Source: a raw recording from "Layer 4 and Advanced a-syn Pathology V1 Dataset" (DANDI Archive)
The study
Alpha-synuclein preformed fibrils, which seed Lewy-like aggregates, were injected into mouse primary visual cortex (V1), and neuronal calcium was imaged there in vivo: layer 4 at 3-6 months after injection, and another mouse line at an advanced stage.

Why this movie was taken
It is one of many recordings made to follow V1 activity over months. This is a spontaneous activity run in live Scnn1a-Cre:GCaMP8s mouse 1271, 3 months after injection; the file does not say whether it received fibrils or was a control. GCaMP8s, targeted mainly to layer 4 excitatory neurons, brightens when they fire; it does not label aggregates. Left: two-photon fluorescence, fixed contrast. Right: same field, rise above each pixel's 30th percentile in this clip (dF/F), black 0% to white +103%; fine speckle is noise, embossed edges are tissue motion. Steady brightness does not show on the right. The clip is an excerpt (raw frames 1681-2280 of 3000, 10 Hz), four averaged per frame: 150 frames, 0.4 s apart, 0 to 59.6 s, so faster events are blurred. Frames were rigidly aligned and smoothed; bleaching was not corrected. Scale not recorded; the view may be rotated or mirrored. No stimulus is listed.

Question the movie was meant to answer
Which neurons in the field change in calcium during a spontaneous run, when, how often, and are any changes shared between cells?

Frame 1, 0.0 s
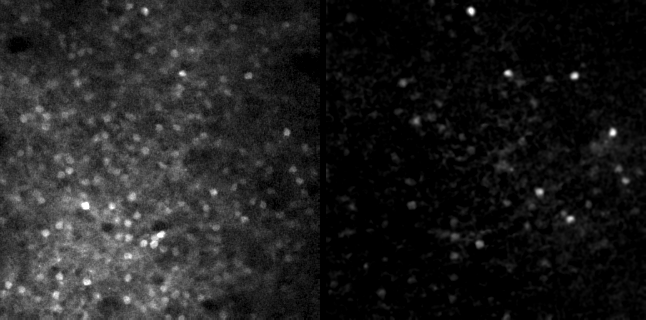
The tissue is a sheet of excitatory neurons in mouse V1, mainly layer 4, the main cortical target of visual input from the thalamus. These cells also excite one another and are restrained by local inhibitory neurons, which are unlabelled here. When a neuron fires, voltage-gated channels admit calcium; GCaMP8s binds it and brightens, then dims as the cell pumps calcium out. The small round profiles are cell bodies, the haze between them is probably labelled dendrites and axons plus out-of-focus cells, and the dark gaps are probably blood vessels.

With no stimulus listed, the run asks which neurons become active on their own, and whether they do so together. Fibril-seeded aggregates might disturb that balance, but this animal's treatment is unknown and aggregates are not visible.

At the start, activity is sparse: about seven scattered somata stand clearly above their own baselines, mostly in the half of the field with dimmer resting fluorescence, with several fainter ones, including a few in the close-up. Most labelled cells are near baseline. Several of the brightest somata barely register in dF/F, so their brightness probably reflects high indicator expression or steadily raised calcium rather than a new burst. One frame cannot show whether the active cells fired together or are at different stages of decay.

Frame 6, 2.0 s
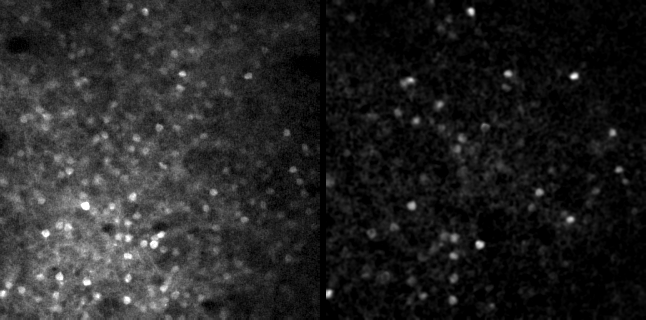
Activity spreads to more neurons, but in staggered fashion rather than as one population burst. By 0.4 s two neighbouring somata and a third farther off in the close-up have brightened. The third largely fades by 1.2 s, while the neighbours remain raised. Another cell climbs more gradually to about 1.2 s, an edge cell appears at about 0.8 s and stays bright, and a loose group of weaker cells rises near 2.0 s. Shared input or mutual excitation could explain the near-coincident rises, but so could chance, and 0.4 s averaging hides their true order.

Among the cells active at the start, one in the dimmer half gradually fades while others stay high. GCaMP8s usually dims within about a second of a brief burst, so the persistent cells are probably still firing repeatedly, with calcium entry roughly matching removal. Their different courses argue against all of them simply decaying from one shared event.

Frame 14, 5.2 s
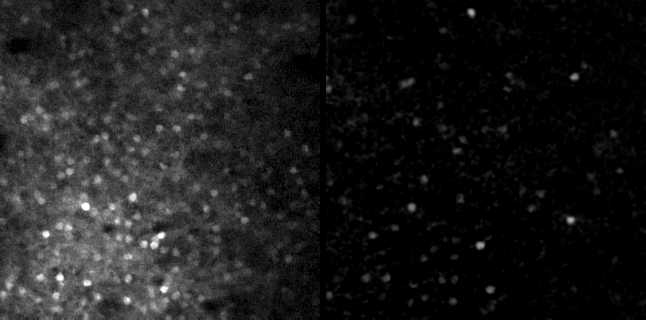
The population quietens as many neurons that were active at 2.0 s stop firing or slow down and clear their calcium, while a few remain active. The two neighbouring cells in the close-up fade strongly by 3.2 s, though both brighten again at 4.0 s, the lower one more, so at least that cell probably fired again. Several cells in the dimmer half also decline. The edge cell lasts longer, fading by about 4.0 s. These staggered ends again suggest individual firing histories rather than one shared event.

A persistently raised cell in the close-up brightens at 2.4 s, then eases down but stays high, probably because its firing rate dropped without stopping. Another close-up cell and one at the field's top edge hold steadier. Meanwhile one neuron low in the close-up brightens as a ring at 4.8 s, its cytoplasm outlining the darker nucleus, and halves by 5.2 s, consistent with a brief burst. A well-separated cell beyond it climbs slowly from about 3.2 s, suggesting repeated firing.

At 5.2 s nearly the whole field dims together by about 5%, perhaps from less neuropil activity, though the tissue also shifts slightly, so part of the last fall in single cells may not be theirs.

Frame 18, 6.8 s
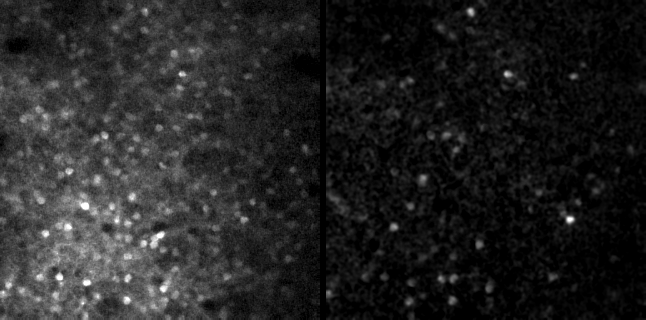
Activity begins to rebuild across the sheet, with a weak, widespread lift plus a few separate bursts. From about 5.6–6.0 s the haze rises, first in the upper tissue and then across most of the field by 6.8 s. It probably reflects returning neuropil activity, perhaps from shared input or a change in brain state, although a slight focus shift could also raise it.

Against that lift, individual neurons still differ. One upper-field soma, active at the start and since faded, stays low to 6.0 s, climbs at 6.4 s and is strongly raised by 6.8 s, as expected for renewed firing rather than a first burst. A lower close-up cell peaks earlier, at 6.4 s, and is already falling. A loose cluster of about four neighbours appears weakly between 6.4 and 6.8 s, suggesting partly shared drive, though some of their signal may be surrounding neuropil.

Meanwhile one persistent close-up cell fades while another strengthens, and a strongly active cell in the dimmer half brightens again, probably through renewed firing. The top-edge neuron remains active.

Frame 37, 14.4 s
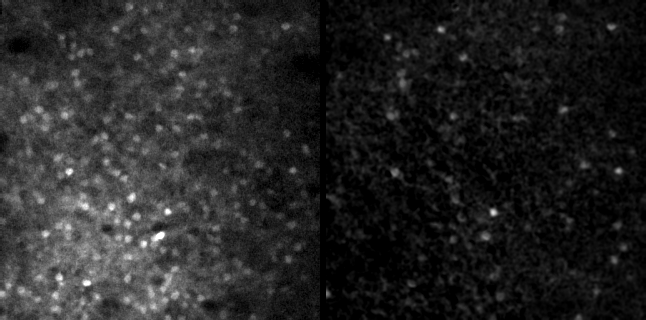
The broad rise in activity does not grow into a population burst, but it comes in waves. The haze peaks at about 8.0–8.4 s, sinks by 9.6 s, returns at 10.8–12.0 s and rises again at 14.4 s. During the second wave fewer somata are strongly active than at almost any other time, so the lift probably reflects subthreshold or distant input carried by labelled processes, or a small focus change, rather than local somatic firing. In mouse V1, neuropil signals are coherent over at least 200 µm and more correlated than cells are [PMC5519560].

The active set also turns over. The upper-field neuron that burst at 6.8 s falls below half by 8.0 s, while the top-edge neuron and the strong cell in the dimmer half decline over several seconds, probably as repeated firing tapers off. A neuron close to the top-edge cell brightens by 8.0 s and stays modestly raised.

One close-up soma, weakly raised from 10.4 s, jumps at 12.8 s and has dimmed by 13.6 s, as expected for a burst. The cell at the close-up's edge, active at 8.0 s, brightens with it and peaks again at 14.4 s, showing recurrent activity, but one coincidence does not establish coupling.

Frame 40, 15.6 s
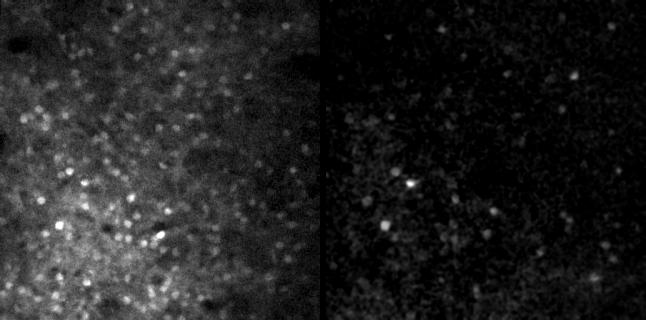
A brief, field-wide lift peaks at 14.8 s and then withdraws from the upper tissue, leaving two cells on the side with brighter resting tissue as the strongest responders. About a dozen neurons begin to rise at 14.4 s, several of them in the upper field, and most have faded by 15.6 s. Such timing sits at the edge of what chance would give, so shared input is plausible but not shown.

The first of the two, near baseline at 14.4 s, rises at 14.8 s as a ring of cytoplasmic GCaMP8s, peaks at 15.2 s and has only begun to ease by 15.6 s, consistent with a burst lasting several hundred milliseconds. The second is moderately raised at 15.2 s and becomes the strongest responder at 15.6 s. A lag of one to two frames could reflect local excitation passed on through other cells or shared drive with different firing thresholds, but a single pairing could also be chance.

Meanwhile, the soma that was brightest at 14.4 s dims steadily, probably clearing calcium as firing slows; its neighbour brightens briefly at 14.8 s, then fades. In the upper field one neuron strengthens by 15.6 s; it was among the most active at the start, so it is being re-recruited. The haze persists longest in the lower tissue around the pair, suggesting local neuropil activity, though a small tissue shift could contribute.

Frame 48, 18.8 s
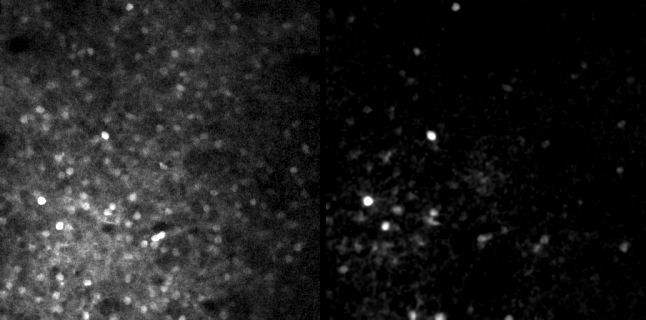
Activity passes from one small set of neurons to another, with partly overlapping time courses. The second cell of the bursting pair is already much dimmer at 16.0 s, consistent with a brief burst. Its partner, still moderately raised, instead brightens strongly again by 16.8 s, probably through renewed firing before its calcium had cleared. It stays intense to 18.4 s, so the pair shared an onset but not a course.

As the haze lifts at 16.0–16.4 s, about a dozen scattered neurons step up together, slightly more than chance would give. Some, in the close-up and upper field, halve by 16.8 s like brief bursts. Two distant neurons, one of them at the top edge beside the top-edge cell active at the start, stay high through 17.6 s before weakening. Shared input is plausible, with each cell's own excitability setting how long it fires.

Two other well-separated neurons, near baseline at 17.6 s, rise at 18.0 s and are intensely bright by 18.4 s, remaining so at 18.8 s, suggesting a strong burst or continuing firing. Most labelled cells do not join either group, so recruitment stays sparse. The haze largely fades by 17.2 s, then persists in patches around the active lower cells, perhaps as local neuropil activity, although edge-like signals beside a probable vessel suggest some tissue motion.

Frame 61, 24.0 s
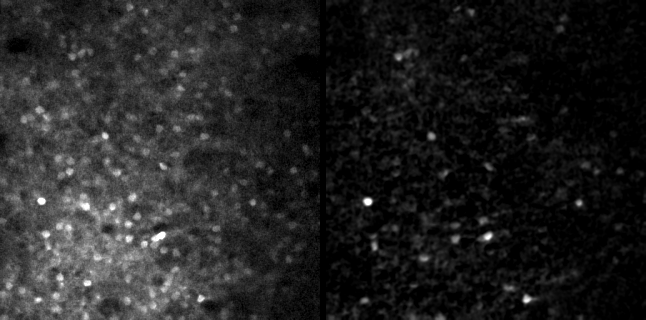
The two neurons that rose together by 18.4 s now part ways, which favours sustained firing over a single burst in both. Each stays strongly raised through 21.6 s, far longer than one burst should leave behind, as jGCaMP8s has a half-decay of about 200 ms in mouse brain [PMC10060165]. The upper one then fades in steps to 24.0 s, while the left one remains intense and only begins to ease. Any shared trigger therefore did not set how long they fired; intrinsic excitability or separate synaptic inputs probably did.

Recruitment also moves on. The third strong close-up cell roughly halves by 20.4–20.8 s. A soma beside the probable vessel builds gradually to a plateau from 21.2 s and stays close to it at 24.0 s, while its close neighbour peaks at 22.0 s and has fallen to half by 23.2–23.6 s. Local coupling or common input could link their rise, but not their duration, and tissue motion near the vessel may add signal. A distant neuron in the dimmer half climbs to about 22.0 s and holds to 23.2 s, and another near the lower edge brightens steadily between 23.2 and 24.0 s, as two at that edge subside. No population burst appears.

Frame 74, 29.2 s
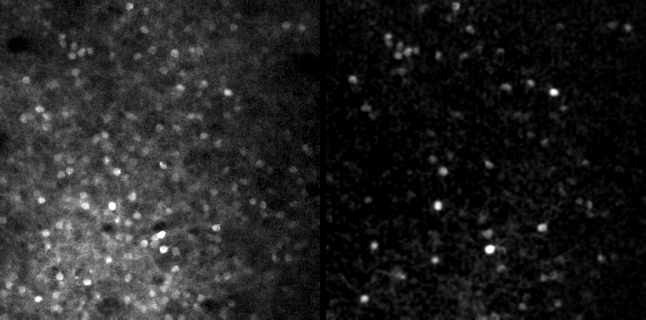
The sheet exchanges one active set for another, and by 29.2 s about twice as many neurons are active as at 25.6 s. The left neuron of the pair that rose together by 18.4 s stays intense through 25.6 s, then falls over about 3 s and is nearly at baseline by 29.2 s. Its firing probably tapered off after several seconds, letting calcium extrusion win. The lower-edge cell and the one in the dimmer half also subside.

Newcomers follow different courses. A central close-up soma climbs from about 25.6 s to a peak at 29.2 s, suggesting firing that repeats or accelerates. A soma to its right is already high at 24.8–25.6 s and eases slowly. Another ramps up over about 2 s to 26.4 s and has fallen below half by 27.6 s, so its firing probably accelerated and then stopped. A cell near the probable vessel, moderately raised at 27.2–28.0 s, dips and then jumps at 29.2 s. A neuron in the upper field appears at 26.0–26.4 s and stays high.

At 27.6 s about a dozen neurons step up together, the upper cluster among them, which modestly supports shared drive. The haze rises with that step but is lower at 28.0–29.2 s while the cells stay active, so this recruitment is unlikely to be neuropil spillover.

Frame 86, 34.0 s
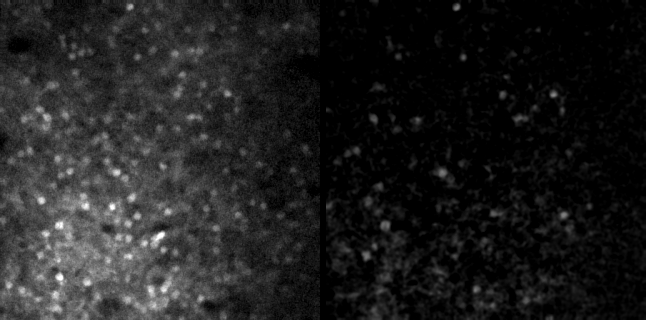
Many of the neurons recruited by 29.2 s wind down, but at different rates. The cell near the probable vessel does not simply lose calcium: it eases to about 30.4 s, brightens almost fully again at 31.2 s and only then declines, so it probably fired a second burst. The central soma stays clearly raised to 32.4 s and then fades. The upper cluster also lasts until about 32.4 s, so its members share a sustained episode, perhaps through common input.

Brief bursts occur on top of this decline: one close-up soma flares at 30.0 s and has dimmed by 30.8 s, and another, low in the close-up, jumps at 32.0 s, peaks at 32.4 s and is mostly gone by 34.0 s. A top-edge neuron, the one that fired at 16–18 s rather than the one active at the start, strengthens to the same 32.4 s peak, as do a few other scattered cells, hinting at weak shared drive.

By 34.0 s somatic activity is faint, while haze and new weak profiles appear in the lower tissue. Resting profiles look blurred and altered there too, so a focus shift may explain part of both changes.

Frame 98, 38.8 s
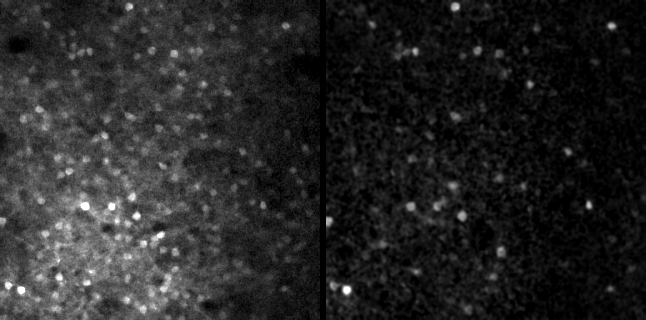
Activity rebuilds from the 34.0 s lull, most clearly as a near-synchronous rise of scattered neurons after 37.2 s. At that time the upper field is almost silent, including the top-edge cell. By 38.0 s that cell, members of the upper cluster and several other upper neurons rise together, and most are stronger at 38.8 s. This is the second return of the cluster, strengthening the case for shared drive, though most labelled cells still do not join.

Other neurons keep their own timing. A soma near the lower corner bursts at 35.6 s, dims by 37.2 s, then fires again to its highest level at 38.8 s. A central close-up cell stays raised from 35.6 s, suggesting repeated firing, while a neighbour peaks at 36.4 s, sinks and recovers. In the dimmer half, a neuron flares at 37.2 s and is fading by 38.8 s.

The tissue blurs at 35.6 s, so the haze and streaks are probably partly motion, but the strongest somata also brighten in raw fluorescence.

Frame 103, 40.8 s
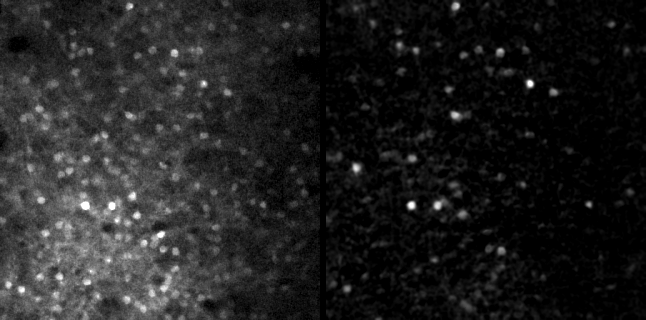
Three well-separated neurons step up together at 39.6 s, another shared onset that still recruits only a small part of the sheet. One lies in the upper field and two in the close-up. The left close-up cell starts near baseline, while the central one was already moderately raised. All three remain high through 40.8 s, probably through continued firing. Common input could produce this timing, but chance remains possible.

As the central soma brightens, a faint thin process appears to extend from it at 39.6–40.4 s. It is probably a dendrite carrying calcium from back-propagating spikes, though slight tissue movement could contribute.

The neurons that rose by 38.8 s now diverge. The lower-corner cell fades steadily, as expected when firing stops or slows, and an upper-field cell on the dimmer side falls quickly. The top-edge neuron stays active, while within the upper cluster one member dims as another strengthens, so any shared drive does not set a common duration. Other upper neurons brighten by 40.8 s, keeping recruitment staggered.

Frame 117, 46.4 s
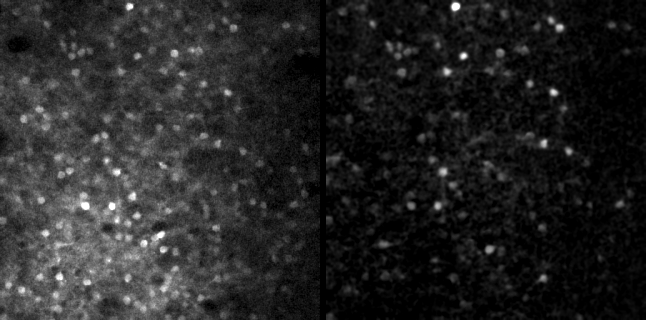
Activity shifts toward the upper field as new neurons ramp up while most of the set active at 40.8 s winds down. In the close-up, the upper soma fades by 42.8 s, but the left-edge cell declines slowly and is still moderately raised past 45 s, so its firing probably tapers off rather than stops. The lower pair diverges: the left cell dips at 42.4 s, then holds to about 45.2 s before weakening, while the right one falls to less than half by 42.4–43.6 s and recovers at 44.4–44.8 s, probably through renewed firing.

One upper soma climbs from weakly raised at 40.8 s to its brightest at about 45.2–45.6 s, and the top-edge cell strengthens again from 44.0 s, both suggesting repeated or accelerating firing. Of two upper neighbours, one jumps at 44.0 s while the other is still high; that one declines only gradually after 44.4 s. Their overlap gives little sign of competition and fits separate inputs.

By 46.4 s several more somata brighten at scattered sites, and about five upper-cluster members are weakly raised together, again suggesting shared drive. The haze is also higher, but a streak beside the large dark gap suggests tissue motion contributes. Recruitment remains sparse.

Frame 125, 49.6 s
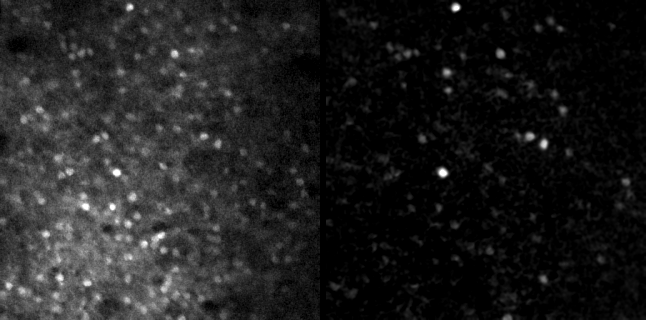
The sheet reaches its most shared episode of the excerpt. At 46.8–47.2 s the haze lifts and more neurons join abruptly, until about 34 of some 285 cell-sized profiles are strongly raised at once, against about 24 expected if each kept its own rhythm at random times. The number stays high to 49.2 s. Shared input or a change in brain state probably raised many cells together, although about nine in ten profiles still do not join.

The central soma is moderately raised, then intensely bright from 46.8 s through 49.6 s, so it is probably firing repeatedly. A thin process below it is faintly visible at 46.8 and 48.0 s, perhaps a dendrite carrying calcium. Two separate neurons, one in the upper field and one near the large dark gap, reach high levels together by 47.2 s. The latter's close neighbour peaks later, at 48.4–49.2 s, compatible with staggered shared drive. Another adjacent pair brightens at 48.0 s, but one cell fades by 49.2 s while the other lasts, so their output differs even if their input is shared.

The upper cluster is strongest at 46.8–48.8 s. At 49.6 s it dims along with the haze and many somata; this looks like withdrawal of shared drive, but the raw image darkens too, so a focus shift may contribute. The top-edge cell remains bright throughout.

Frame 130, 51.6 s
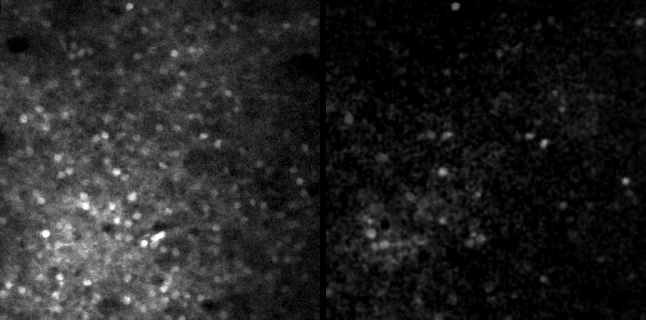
Somatic activity winds down over most of the sheet, as the neurons that had been firing for seconds slow and clear their calcium. The central soma, still intense at 50.0 s, falls by 50.4 s, then eases slowly and remains raised at 51.6 s, so its firing probably tapers off rather than stopping. The top-edge cell holds until 50.4 s, then dims to less than half by 51.6 s, and the pair near the large dark gap declines gradually. The upper cluster is nearly silent by 51.2 s, ending its shared episode while these cells outlast it.

A few neurons go the other way: a soma beside the probable vessel is weakly active from 50.0 s, and a distant cell in the dimmer half rises at 51.2 s and stays up.

From 51.2 s haze spreads through the brighter lower tissue, with a thin process and several weak somata by 51.6 s. Returning neuropil activity could contribute, but a new dark spot in dF/F and altered resting profiles there suggest a focus shift, so I would not count this as shared recruitment.

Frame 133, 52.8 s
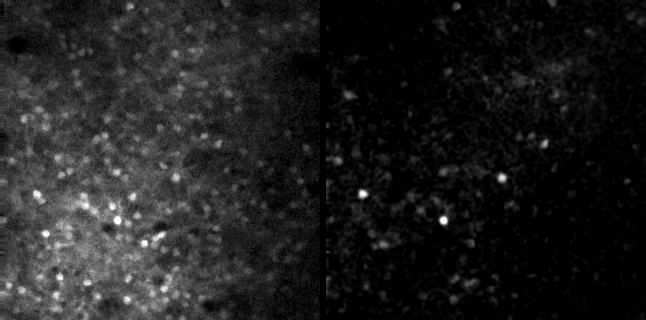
Three well-separated neurons begin firing strongly in staggered order, while most of the sheet stays quiet. A close-up soma that was only weakly raised at 51.6 s jumps at 52.0 s and remains intense through 52.8 s, probably because repeated spikes keep calcium entry ahead of extrusion. A second, at the right of the close-up, jumps at 52.4 s. A third, to the left, is modestly raised from 52.0 s and surges only at 52.8 s, suggesting accelerating or renewed firing. Their onsets within about a second could reflect shared drive reaching threshold at different times, but chance remains possible.

The soma that was brightest in the close-up at 51.6 s falls to about half by 52.4 s and stays weakly raised, as expected if its firing has nearly stopped, and the distant cell in the dimmer half also fades, so its episode was short.

The lower haze and thin process recede as the dark dF/F spot disappears, which suggests they came partly from a focus shift. The resting tissue is still somewhat displaced at 52.4–52.8 s, so weak changes there remain doubtful. The three bursts are large and also brighten in raw fluorescence, so they are probably real activity.

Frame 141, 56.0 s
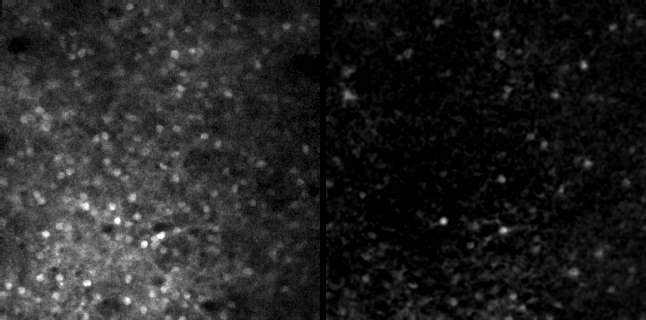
The three strong bursts end separately, so any shared trigger again failed to set their duration. The left cell falls to under half by 54.0 s, then stays moderately raised to about 55.6 s, longer than one brief burst would explain. The right cell stays intense to 53.2 s, then drops to a modest level that persists. The middle soma eases more slowly and remains clearly raised at 56.0 s, probably because its firing tapers off.

Other neurons take over. One at the lower edge appears abruptly and strongly at 53.2 s and fades over about 3 s; the resting tissue is most displaced in that frame, but the cell outlasts it. Just below the right cell, a neighbour builds to 54.4 s and fades by 55.6 s, while an upper-field cell peaks near 54.0 s and again at 55.2 s. At 55.6 s about eighteen scattered profiles, in the upper and lower field, step up modestly together, more than chance would give. Weak shared drive could do this, though the lower haze rises at the same moment.

Beside the probable vessel, a soma and thin, dendrite-like processes brighten by 56.0 s. Dendritic calcium could contribute, but resting profiles change and lower tissue gains edge-like texture, so a focus shift may explain much of it, and perhaps some of the weak newcomers.

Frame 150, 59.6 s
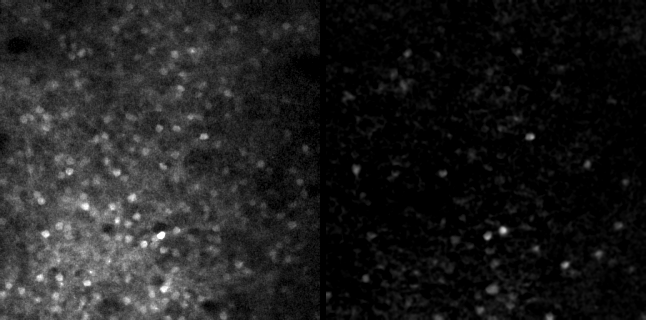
A small group of neurons reaches peak activity almost together, then disengages at different rates. The soma beside the probable vessel becomes intense by 56.8–57.2 s and eases only slowly to 59.6 s, so it is probably firing repeatedly. Its thin processes fade as the soma brightens, which favours the focus shift for them over spike-driven dendritic calcium; the soma's own rise now looks real.

Several separate cells, including one in the lower left of the field, also peak at 56.8–57.2 s. That supports brief shared drive, although the lower haze at 56.8 s may inflate some of these signals. The lower-left cell dims quickly, while others decline over about 2 s.

The vessel-side cell's neighbour follows by 57.6 s and stays raised, compatible with local excitation or common input. The middle soma of the earlier trio returns nearly to baseline, while an upper close-up neuron and one at lower right build up later. The excerpt ends with sparse, changing recruitment and no population burst.

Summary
Excitatory neurons in mouse V1, mainly layer 4, combine thalamic and local input. Their spikes admit calcium, which GCaMP8s reports until the cells clear it. Here activity stayed sparse, passing between small, partly overlapping groups. Several scattered neurons were active at 0.0 s. Weak, field-wide lifts of the haze came and went (about 8, 11–12 and 14.4–16.4 s), the second with almost no somatic recruitment. Paired bursts followed at 14.8–15.6 s, then two distant neurons rose together by 18.4 s but stopped separately. Recruitment grew to 29–30 s, sank by 34.0 s, and returned, strongest in upper-field neurons, at 38.0–38.8 s. It reached its largest shared episode at 46.8–49.2 s, when a central soma, a top-edge cell, the upper cluster and many others were active together, and collapsed at 49.6 s. Three neurons burst at 52.0–52.8 s, and another small group peaked at 56.8–57.2 s. In the strongest responses calcium typically took about 2.4 s to fall by half, against about 200 ms for the sensor itself in mouse brain [PMC10060165], so many cells probably kept firing. No burst involved most of the population.

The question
Largely answered for this minute. Of some 250–285 cell-sized profiles that changed, most made one to a few distinct rises, about 2.5 per minute on average, a figure that depends on the threshold. Two neighbouring top-edge cells took turns: one active at 0–13 s, the other repeatedly from about 15 s (quiet at 37.6 s, bright at 47–50 s). Two different central somata also recur, one at 25–33 and 38–49 s, the other at 24–33 and 46–51 s. Some sharing exceeds chance: at 46.8–49.2 s up to 34 profiles were strongly raised together, against about 24 when each trace was shifted randomly in time, and joint onsets at 38.0 and 55.6 s (15 and 18 profiles against 12) also exceed it. Those at 14.4, 16.0–16.4 and 27.6 s are borderline, and small coincidences at 18.4, 39.6 and 56.8–57.2 s remain compatible with chance. Most cells do not join, and 0.4 s averaging hides firing order. Tissue displacement at 33.6–36.0 and 52.4–53.2 s, and perhaps at 51.6 and 56.0 s, weakens some apparent sharing, but the 46.8–49.2 s episode survives realignment. Treatment is unknown, so nothing here can be attributed to fibrils.

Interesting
1. The upper cluster returns, weakly raised together, at 27.6–32.4, 38.0–41.6 and 46.8–48.8 s. Once local background and the shared trend are removed, its wider membership correlates no better than chance (mean 0.06), but three adjacent members do at 0.5–0.7. A few cells may form a local subnetwork while the rest follow broader drive. Confidence is moderate for recurrence, low for wiring. Test over the full run, then stimulate single members optogenetically.

2. Neurons that start together often stop separately: the left cell of the 18.4 s pair stays intense to 25.6 s while its partner fades by 24.0 s. Shared input may start firing while cell-specific excitability or input sustains it. Confidence is high for the divergence, low for the cause. Test with faster imaging, targeted recordings, and running and pupil tracking.

3. The haze and the somata can separate: at 10.8–12.0 s the whole field lifts while only three to eight profiles are strongly active, whereas at 46.8–47.2 s both rise together. The haze may report distant or subthreshold input that recruits local cells only in some states; slight focus changes are an alternative. Confidence is moderate for the pattern, low for its meaning. Test with volumetric imaging, axonal indicators from the thalamus, and behavioural state recorded alongside.

